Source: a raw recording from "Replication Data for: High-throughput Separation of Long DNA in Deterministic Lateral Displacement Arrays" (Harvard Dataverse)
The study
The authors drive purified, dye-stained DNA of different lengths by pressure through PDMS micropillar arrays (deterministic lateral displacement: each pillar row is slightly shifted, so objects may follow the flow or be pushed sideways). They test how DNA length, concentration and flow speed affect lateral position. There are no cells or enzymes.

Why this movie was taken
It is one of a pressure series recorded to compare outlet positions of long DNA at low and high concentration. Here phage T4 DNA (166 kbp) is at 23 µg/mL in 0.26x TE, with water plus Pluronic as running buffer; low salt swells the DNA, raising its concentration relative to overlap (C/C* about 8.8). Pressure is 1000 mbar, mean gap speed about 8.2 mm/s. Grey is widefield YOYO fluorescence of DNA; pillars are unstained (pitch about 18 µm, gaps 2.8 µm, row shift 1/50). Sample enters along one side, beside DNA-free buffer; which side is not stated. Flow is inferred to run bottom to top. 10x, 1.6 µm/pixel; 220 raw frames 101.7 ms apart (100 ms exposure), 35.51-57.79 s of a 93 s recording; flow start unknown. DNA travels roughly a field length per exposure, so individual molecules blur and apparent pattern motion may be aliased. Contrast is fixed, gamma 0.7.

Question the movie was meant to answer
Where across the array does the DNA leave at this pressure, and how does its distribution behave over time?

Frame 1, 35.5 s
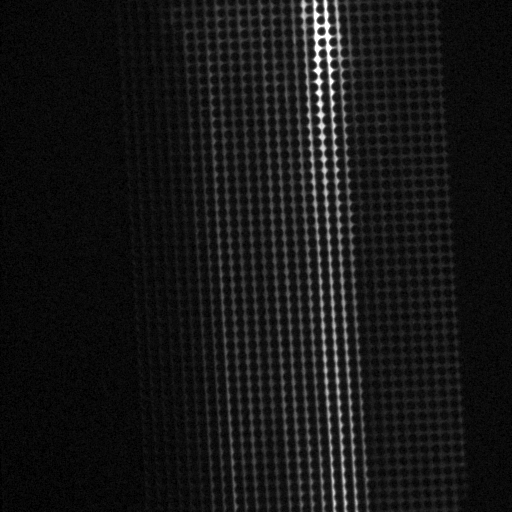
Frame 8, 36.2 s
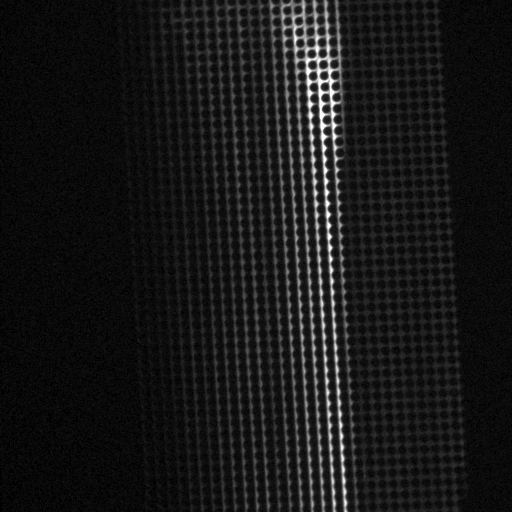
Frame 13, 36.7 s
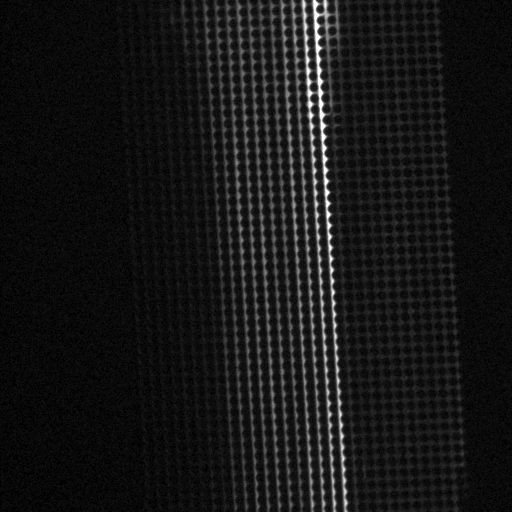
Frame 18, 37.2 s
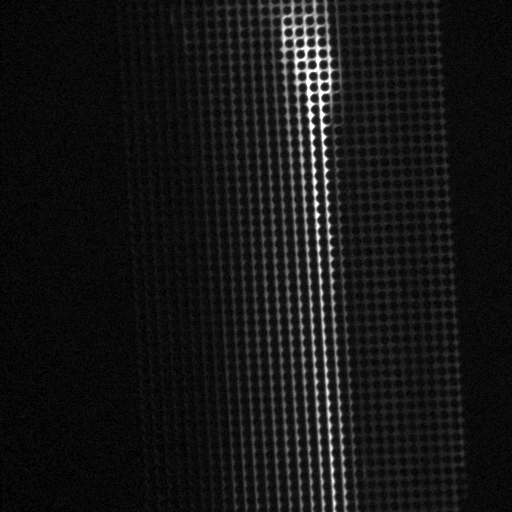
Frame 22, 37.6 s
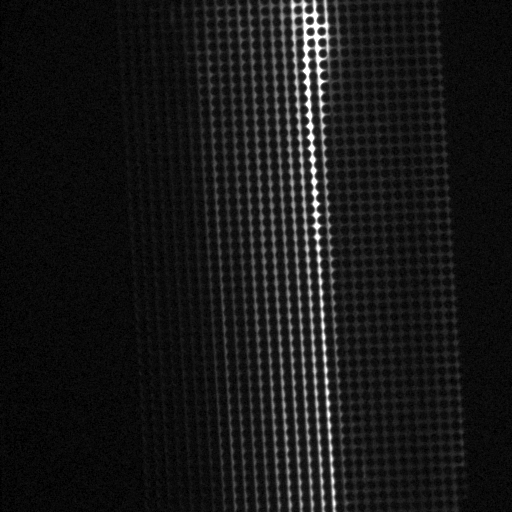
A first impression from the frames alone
Entangled T4 DNA fills and empties the outlet pockets about once per second under constant pressure, while the inlet end shows no such beat. DNA repeatedly surrounds pillars near the outlet, collapses to one or two lanes and clears (peaks noted near 36.4, 37.3, 38.5, 40.5, 47.4, 49.8, 51.7, 52.9, 54.8, 56.0 and 57.4 s, with weaker ones between). Size-based bumping at steady pressure predicts a steady profile. The beat is local to the last rows, which suggests a self-sustained storage and release cycle (elastic stress, or vortex growth and shedding) triggered by outlet geometry. The notes report related concentrated-DNA arrays with vortex shedding near 1 Hz, and steady filling of the same pockets at 10 mbar. The 100 ms exposure fills almost the whole frame interval, so a fast oscillation aliased to 1 Hz would be strongly attenuated. Aliasing is therefore unlikely, though not excluded.

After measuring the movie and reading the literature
DNA pulses near the outlet, once per second
In one movie of concentrated long DNA pushed fast through a forest of tiny pillars, all 20 detected bursts of DNA filling the spaces between pillars were confined to the region near the outlet, recurring irregularly about once a second; four slower-flow movies lack them, and they are probably a local form of the elastic flow waves already described for such solutions.

What could not be tested comes first: there was no second 1000 mbar recording, no dilute control, no pressure log, and no view of the true inlet or the array exit. Everything below rests on one movie and 20 events.

Concentrated T4 DNA at 1000 mbar runs up the pillar array as a few bright lanes. Near the top of the field it repeatedly spreads into the gaps between successive pillars, so pillars appear as dark discs in a bright mesh, then collapses back into lanes. The first reader saw this correctly. In 20 of 20 events the pocket signal changes more than three times as much here as 0.6-0.8 mm upstream; a stricter rule gives 17-18 of 20. Power in the 0.7-1.5 Hz band exceeds every one of 2000 red-noise surrogates and peaks at 0.98 Hz in both halves of the movie. Upstream lanes show no excess, although an injected 10-15% oscillation is detected there. Duplication, drift, lamp changes, saturation and excerpting do not explain it, and a sinusoid aliased through a 100 ms exposure would be too weak.

The rhythm should not be oversold. Intervals vary by a third, their regularity is marginal against noise and vanishes at the strictest threshold, and one spell of over a second is nearly silent.

The events travel. Pockets about 100 um upstream lead in 17 of 20 events and never trail; columns light up left to right in 18 of 20, although a cruder measure gave 14 of 20. A global pressure flicker should act on all columns together. But travel also counts against a cycle of filling and discharge in place, and no slow-fill, fast-release asymmetry was found. Slow drift is shared with upstream lanes, whereas the beat is not, and upstream peaks precede events only at chance level. The pulse therefore arises or is strongly amplified inside the field.

At 10-200 mbar the same rows hold DNA in their gaps steadily, relative SD 0.02-0.09 against 0.54. That a steady state became intermittent is inference, since the band lies elsewhere in the array at low pressure. Vortices and entanglement are not resolved.

The source paper reports the instability in this condition: its Fig. 4A caption calls the stream highly unstable at 8.2 mm/s and stable when dilute or slow, and Fig. 4C shows a wave peak near the outlet. Nearest in print is PMC10603618, with a peak near 1 Hz, DNA accumulating in vortices and instabilities generated at an array inlet; PMC10893274 describes gap vortices that accumulate and shed DNA. This is a new case of a known kind. What remains new is confinement to the rows near the outlet; whether the outlet itself is the cause is untested.

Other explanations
1. Advected upstream waves or supply fluctuations made visible near the outlet (about 0.12). For: low-frequency coherence with upstream lanes. Against: no 1 Hz power or coherence upstream; precursors at chance (11 of 20 vs 10 expected). A lateral upstream wobble under ~10% amplitude could be missed.
2. Hydraulic fluctuation from the controller, an outlet bubble or compliance tilting the exit streamlines (about 0.1). For: would act where flow converges at the exit; no pressure log. Against: columns respond in sequence in 18 of 20 events; quiet spell in frames 100-115; absent at 10-200 mbar. Weak modulation outside the dense band (0.22 of about 21 grey levels) is little evidence, since little moving DNA is there.
3. Red noise read as rhythm (about 0.05 for the spectral excess; a true clock is not supported at all). Against: p<0.001 against AR(1), also with blur, same peak in both halves. For: interval CV 0.32-0.34, weak ACF return.
4. Aliasing, lamp, drift, saturation (<0.03).
5. Ordinary size-based bumping: predicts a steady profile; contradicted.

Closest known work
Nearest: PMC10603618 (opened): lambda DNA in triangular-pillar arrays; distinct peak at approximately 1 Hz around one pillar in flatwise flow, abrupt DNA accumulation in vortices as waves pass, onset at De 190-230; also instabilities at an array end, the inlet, attributed to the channel-to-array transition. Same: frequency, accumulation and clearing, oblique waves, end effect. Differs: device-wide waves, triangles, 36 um pitch, no outlet confinement; in that device the end instability was not seen at the outlet.
PMC9611613 (source; opened): same sample, pressure and instability; no frequency or last-row localisation in the text.
PMC10893274 (opened): quadratic, hexagonal and disordered arrays of round pillars; cycles of DNA accumulation and shedding in the two vortices in gaps between pillars in the flow direction; frequency and amplitude rise with flow; waves need about 50 rows to start. Same: gap filling and shedding. Differs: waves fill the array after the start-up rows rather than only its last rows.
PMC5827740 (abstract only): viscoelastic fluids change DLD critical size; no oscillation in the abstract.
PMC8537931 and PMC9182659 (abstracts only): elastic instability in single channels; no arrays.
Left as new: confinement of the ~1 Hz pulses to the last visible rows near the outlet, independent of the slower upstream undulation.

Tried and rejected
Peak picking as proof of a clock: rejected; barely more regular than AR(1) noise and threshold dependent. Fixed-column far-lateral lag (x=269 vs 335): interval -8 to 5 frames, unusable. Fixed-column sweep slope, 14 of 20 (p=0.12): inconclusive; replaced by a lag measured around each event's own centre, 18 of 20; this second choice was made after seeing the first. Pure local standing oscillation: rejected, 17 of 20 events move downstream. Upstream precursor: not found, 11 and 9 of 20 against 10 and 10.6 by chance. Upstream 1 Hz power: not found; injection control works. Slow storage and sudden release: no asymmetry. Duplicate frames, drift, lamp and saturation: excluded. Frequency against pressure: not testable, only one pressure above onset.

